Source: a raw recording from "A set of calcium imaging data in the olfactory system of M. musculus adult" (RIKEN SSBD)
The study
In vivo two-photon GCaMP imaging of sensory neurons, their axon terminals in glomeruli, and mitral/tufted cells, comparing activity during nasal airflow and during odors at several dilutions.

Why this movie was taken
It is one trial of a concentration series (guaiacol and acetophenone at several dilutions, plus blanks), not chosen for what it shows. A living, tracheotomized mouse has GCaMP3 (brighter when calcium rises) in mitral/tufted cells; that these are dendrites in glomeruli is inferred. Odor: guaiacol 1:2700, inferred from the file label. Artificial sniffing, one cycle per 0.6 s (inferred). Both panels show the same 505 x 24 µm strip, 0.66 µm per pixel, enlarged 3x. Top: gray fluorescence, fixed contrast, lightly smoothed. Bottom: dF/F against the mean of 48-53 s, 4 µm blur: black no change, red +30%, yellow +80%, white +150% or more, blue -25%, cyan -50%. 198 frames, 0.111 s apart, each the mean of 3 scans, cover 48.0-69.8 s of a 73 s recording. Stimulus times are not recorded; odor onset near 55 s is inferred from other sampled trials. No motion or bleaching correction; detector offset not subtracted.

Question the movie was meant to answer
Does fluorescence in this strip change around the presumed odor period at this dilution, and if so where, when and in which direction?

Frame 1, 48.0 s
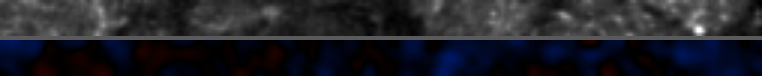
The mitral and tufted cells, the output neurons of the olfactory bulb, are at rest or firing only in the background here, before the presumed odor. The strip probably cuts through their apical dendritic tufts in several glomeruli: GCaMP3 shows finely textured, brighter stretches separated by dimmer gaps, with one small, very bright spot that could be a thick dendrite or a cell with high resting calcium.

Each glomerulus normally gathers axons from sensory neurons expressing one odorant receptor. Their glutamate depolarizes the tufts, and calcium enters through NMDA receptors and voltage-gated channels. Periglomerular and short-axon cells inhibit the same tufts and the sensory terminals, so an odor can raise calcium in one glomerulus and lower it in another. Airflow alone can also drive some sensory neurons mechanically, so artificial sniffing may set a rhythmic baseline from which suppression could be seen.

Guaiacol at 1:2700 will test which tufts are excited, suppressed or indifferent. For now, dF/F shows only weak, patchy departures in both directions, with slightly more negative patches in the brighter half. This frame lies within its own baseline window, so these are probably noise, slight movement or sniff-phase fluctuation; one frame cannot separate them.

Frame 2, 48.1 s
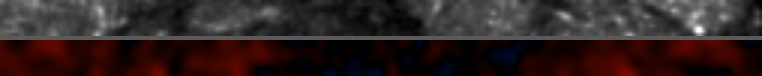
Fluorescence rises weakly in several tufts at once within about 0.1 s, before the presumed odor. GCaMP3 goes from about baseline or slightly below to roughly 4-7% above baseline in the stretches toward both ends, with patches near 11%. The dim tissue between them stays near zero, and so does the textured stretch beside it. The negative patches in the brighter half mostly reversed, so they were not lasting suppression.

One possibility is a shared calcium rise timed to the artificial sniff: airflow-sensitive sensory axons would release glutamate together, and external tufted cells, which burst readily in other preparations, could amplify it. GCaMP3 is not very fast: its calcium release has a half-time of 461 ms at 20 °C, shorter at body temperature (PMC4630588). A 0.6 s rhythm would therefore appear as a shallow ripple.

Slight tissue movement could look similar. A gain change is unlikely, because the textured stretch is as bright as the end that rose. Recurrence every five to six frames would favor a sniff-linked cause, though breathing-independent motion from the airflow would still need excluding.

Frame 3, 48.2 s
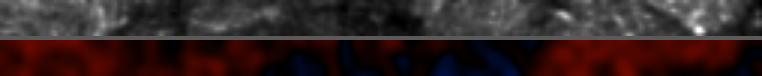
The small calcium rise holds for a second frame in the mitral/tufted dendrites at both ends of the strip. It becomes more even there, about 6-10% above baseline, while the textured stretch just beyond the dim central gap stays near zero or slips slightly negative, so this stretch has still not clearly joined in.

That difference again weakens a uniform gain change. If the textured stretch is a separate glomerulus, its sensory input may respond less to airflow or peak at another sniff phase, or periglomerular inhibition may be restraining its tufts; these are guesses. Slight tissue movement could also produce neighboring patches of opposite sign, and the negative patches are no larger than the earlier flicker. Persistence over 0.1 s fits an indicator that smooths brief calcium entry, but a sniff rhythm still requires a repeat. No odor effect is expected yet.

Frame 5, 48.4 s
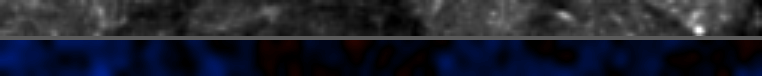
The small rise in the mitral/tufted dendrites has ended and reversed. GCaMP3 in the end stretches falls through baseline at about 48.3 s and is now about 6% below it at the more responsive end and 1-3% below elsewhere. The textured stretch beyond the central gap, already slightly negative, stays about 4% low as the others join it, while the dim gap remains near zero.

Because dF/F is measured against a mean over several sniffs, a dip below zero could simply be the trough of a sniff-linked rhythm, with sensory glutamate release pausing and calcium being pumped out; it need not mean active inhibition. The swing takes about 0.2 s, which warm GCaMP3 can probably follow when calcium falls quickly. Sideways tissue movement is too small to matter here: the structures shift by only about 0.1 µm with each cycle, enough to change these averages by a few tenths of a percent. A shift in depth is not excluded. A renewed rise near 48.7 s would support a sniff rhythm, but not settle its cause.

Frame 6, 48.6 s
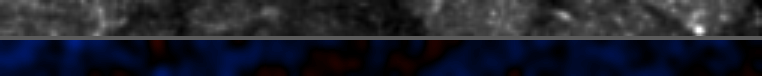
The mitral and tufted dendrites stay in the low phase for another 0.1 s. GCaMP3 remains about 2-5% below its baseline mean in the bright stretches on both sides of the dim gap, and although the negative patches have rearranged, no tuft has clearly rebounded. If this is the trough between sniffs, sensory glutamate release would be low and calcium still near its minimum. The next rise is due at about 48.7 s, so its absence here does not yet count against a sniff rhythm.

The dim central tissue stays within about 1% of baseline, with small patches of either sign that photon noise alone could produce. It carries too little signal to tell a pause in release from a small change in depth or gain.

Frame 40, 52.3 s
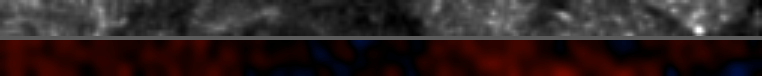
The mitral and tufted dendrites have kept cycling without settling at a new calcium level, and no odor is expected yet. GCaMP3 in the end tufts was about 6% high at 51.8 s, fell below baseline by 52.0 s, bottomed near -9% at 52.1 s and is now 6% above again; the other bright stretches swing somewhat less. The contrast with 48.6 s is therefore one of phase, not lasting activation.

The ripple has a period of 0.60 s, and it keeps that period in a blank trial and in trials with other stimuli. This ties it to the artificial sniff better than to the mouse's own breathing. In a trial of the same strip with acetophenone, the end tufts lost nearly all of this ripple while they were suppressed. A focus artifact should not vanish that way, so much of the ripple is probably calcium driven by airflow through the sensory axons.

The textured stretch beyond the dim gap, on average over these seconds, rises and falls in step with the end tufts but only about a third as far. Weaker airflow-driven input would explain that. Odor responses must outlast or exceed this ripple.

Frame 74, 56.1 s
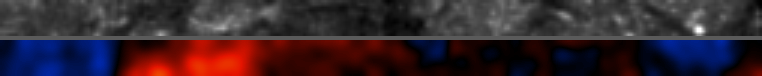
The mitral/tufted tufts now diverge by glomerulus, about a second after presumed odor onset. Between 55.8 and 56.1 s, GCaMP3 rises from baseline to about 25% above it, up to 36% locally, in the stretch between one end and the dim gap. This exceeds the earlier ripple, and its roughly 80 µm span suits one glomerulus, though two are possible. Sensory axons there are probably releasing more glutamate, but guaiacol need not be the cause: in a blank trial of the same strip this stretch also rose, starting about half a second later and reaching about 17% on average. A change in airflow at valve switching, solvent or residual odor could drive part of it.

Across a sharp border, the adjoining end tufts stay about 4-14% below baseline for two sniffs from 55.0 s, which did not happen in the blank. They were low before their neighbor rose, so that glomerulus cannot have started it. Inhibition driven from elsewhere is possible, but reduced sensory drive is as likely: in other work, suppressed mitral/tufted calcium nearly always came with reduced glutamate (PMC8059884).

Tissue around the bright spot is 6-11% low, and it falls in the blank too. The textured stretch dips, then returns near zero.

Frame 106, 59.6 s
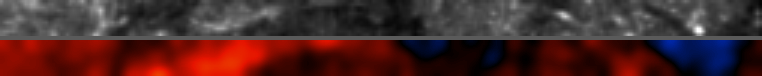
The end tufts are now being excited, while their neighbor stays excited. GCaMP3 in the end tufts climbs out of its dip at about 56.5 s and peaks higher sniff by sniff, from 4% to 10%, 16%, 20% and now 22% above baseline, returning to about zero between sniffs. The blank shows no such build-up, and in trials at 1:100 and 1:300 the same tufts rose sooner, to about 50%. They therefore probably belong to a guaiacol-sensitive glomerulus, whose weak input at 1:2700 needs several sniffs to build. Rebound from the early dip could add to it.

The neighboring glomerulus never returns to baseline, peaking near 36% around 57-58 s and now cycling between about 14% and 27%. The blank averages 17% here against about 22% now, so only part of this can be credited to guaiacol.

The end tufts peak about 0.1 s before the neighbor, although at rest both peaked together. The end tufts have moved earlier in the sniff and the neighbor later, a split absent in the blank and not explicable by one shared movement.

Tissue around the bright spot stays about 8% low, as in the blank. The next stretch shows only small sniff-locked peaks, about 10%, and the textured stretch stays near baseline.

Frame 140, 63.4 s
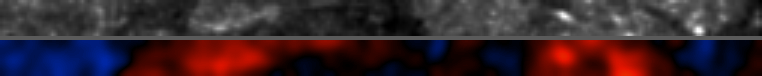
The mitral/tufted dendrites exchange roles: the end tufts lose their excitation, and a second stretch, between the textured tissue and the bright spot, becomes active. The end tufts kept responding to each sniff, peaking at 24-26% near 60-61 s and 20% at 61.3 s, then stopped within one sniff. By 62.3 s they were below baseline, and they now cycle from about -13% to zero.

The second stretch, about 75 µm long, had carried only small sniff-locked peaks; from about 61.5 s it steps up and now cycles between about 11% and 24%, with bright processes near 38%. The blank shows no such step. Trials at 1:100 and 1:300 do, larger and at the same moment the end tufts fall silent, which argues against chance focal drift. In the acetophenone trial the response also ends near 61-61.5 s, so the odor probably stopped about then. An after-response, or release from inhibition as the end tufts fall silent, would fit; neither is shown.

The first glomerulus still cycles between about 9% and 26%, outlasting the end tufts by 1-2 s. Tissue around the bright spot rises slightly above baseline at the cycle's peak, so its depression is lifting.

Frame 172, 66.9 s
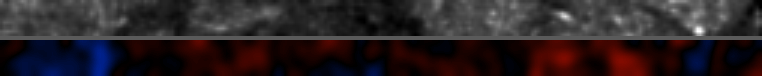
The mitral/tufted dendrites are losing their excitation, while the end tufts remain a little low. In the first responding glomerulus, GCaMP3 fell most of the way by about 64.6 s and now cycles between about baseline and 10% above it. The second stretch falls more slowly and now cycles from about -1% to 11%. Sensory glutamate release has probably waned through odor clearance or receptor adaptation, leaving calcium to be pumped out each cycle; the unrecorded offset leaves this open. In trials at 1:100 and 1:300 both stretches stay raised much longer, so how long they persist seems to depend on odor strength.

The end tufts run from about -14% to zero. From 63 to 66 s they were several percent lower than in the blank, as they were, more deeply, after stronger guaiacol, which fits a brief after-suppression or depleted sensory input. By now the blank has sunk to the same level, so what remains need not be odor-related: slow local drift or bleaching would do.

The textured stretch and the tissue around the bright spot are back near baseline, which argues against uniform bleaching. All the stretches rise nearly together again, restoring the sniff-locked ripple.

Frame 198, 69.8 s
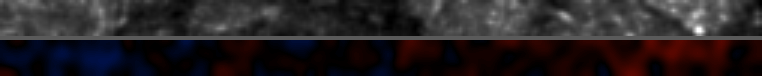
The mitral and tufted dendrites have lost their odor-period excitation and are back to a shared sniff rhythm. GCaMP3 in the first responding glomerulus now moves only about 3-6% either side of baseline, and the second stretch swings from about 6% below to 4% above. Sensory glutamate release has therefore probably fallen to its airflow-driven level. The second stretch's return weakens permanent drift as the cause of its rise.

Tissue around the bright spot goes from about 7% below baseline to 6% above within about 0.3 s, the same swing it had before the odor, so its earlier depression has lifted. The end tufts follow the same cycle from about -14% to just below baseline. The blank ends at the same level, so this late deficit is probably slow drift or bleaching rather than lingering inhibition.

Overall, the excited glomerulus beside the end tufts also responds in the blank and is only partly a guaiacol response. The end tufts' brief dip and later sniff-by-sniff excitation, and the second stretch's late rise, are absent from the blank; the excitation and the late rise also grow in trials with stronger guaiacol, so these fit the odor best. Single trials leave that short of proof.

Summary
Mitral and tufted cells receive glutamate from sensory axons in glomeruli, where periglomerular and short-axon cells can inhibit them. Calcium entry brightens GCaMP3 in their probable dendrites. From 48 to about 55 s these dendrites showed only a shallow ripple, up to 8-10% around baseline, with a 0.60 s period. It is probably airflow-driven calcium: sideways movement is far too small to cause it, and it disappears from the end tufts when acetophenone suppresses them in another trial.

From 55.0 s the end tufts dipped by up to 14% for two sniffs. At 55.8 s the neighboring glomerulus-sized stretch rose abruptly, then cycled between about 12% and 36% until about 62 s, and fell most of the way by about 64.6 s. From 56.5 s the end tufts became excited too, peaking higher sniff by sniff to 26% near 60.7 s, then stopped at about 61.5 s and went slightly below baseline. As they stopped, a second stretch stepped up to about 20%, fading over the next 4-5 s. Tissue around the bright spot was about 8% low until about 62 s. By 69.8 s mainly the shared ripple remained.

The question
Mostly answered. Fluorescence changes around the presumed odor period, in both directions and in at least three places. The blank trial of the same strip decides how to read them. The strongest rise, beside the end tufts, occurs in the blank as well (about 17% against 22-27% here), so most of it could come from airflow, solvent or residual odor. The drop around the bright spot occurs in the blank too. The end tufts' early dip and their rise from 56.5 to 61.5 s, and the second stretch's rise from 61.5 s, do not; the two rises are larger at 1:100 and 1:300. Guaiacol at 1:2700 therefore probably drives the end tufts weakly and late, and the second stretch after it ends. The slightly low end tufts after 66 s match the blank. Stimulus times are unrecorded, movement in depth is unmeasured, and there is one trial of each kind.

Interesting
1. Before the odor, the end tufts and their neighbor peak together in each sniff. During the response the end tufts peak about 0.1 s before the neighbor: they move about 0.06 s earlier and the neighbor about 0.06 s later. The blank shows no such shift, and the end tufts advance further at 1:300 and 1:100 (about 0.10 and 0.15 s). Odor strength may be written in sniff timing as well as size. Confidence is moderate; repeats with recorded sniff and valve times would test it.

2. The end tufts first dip and then build up over several sniffs. Weak input accumulating against early inhibition, or odor arriving slowly, could explain this. In other work suppressed mitral/tufted calcium usually came with reduced glutamate (PMC8059884). Paired glutamate imaging and local GABA-receptor block would separate the two. Confidence is moderate that the sequence is real, low about its cause.

3. The second stretch turns on as the end tufts turn off, in all three guaiacol trials examined. Release from inhibition, an off-response or slow receptor input are possible; confidence is moderate for the timing, low for the cause. Varying odor duration would show whether it follows the offset.

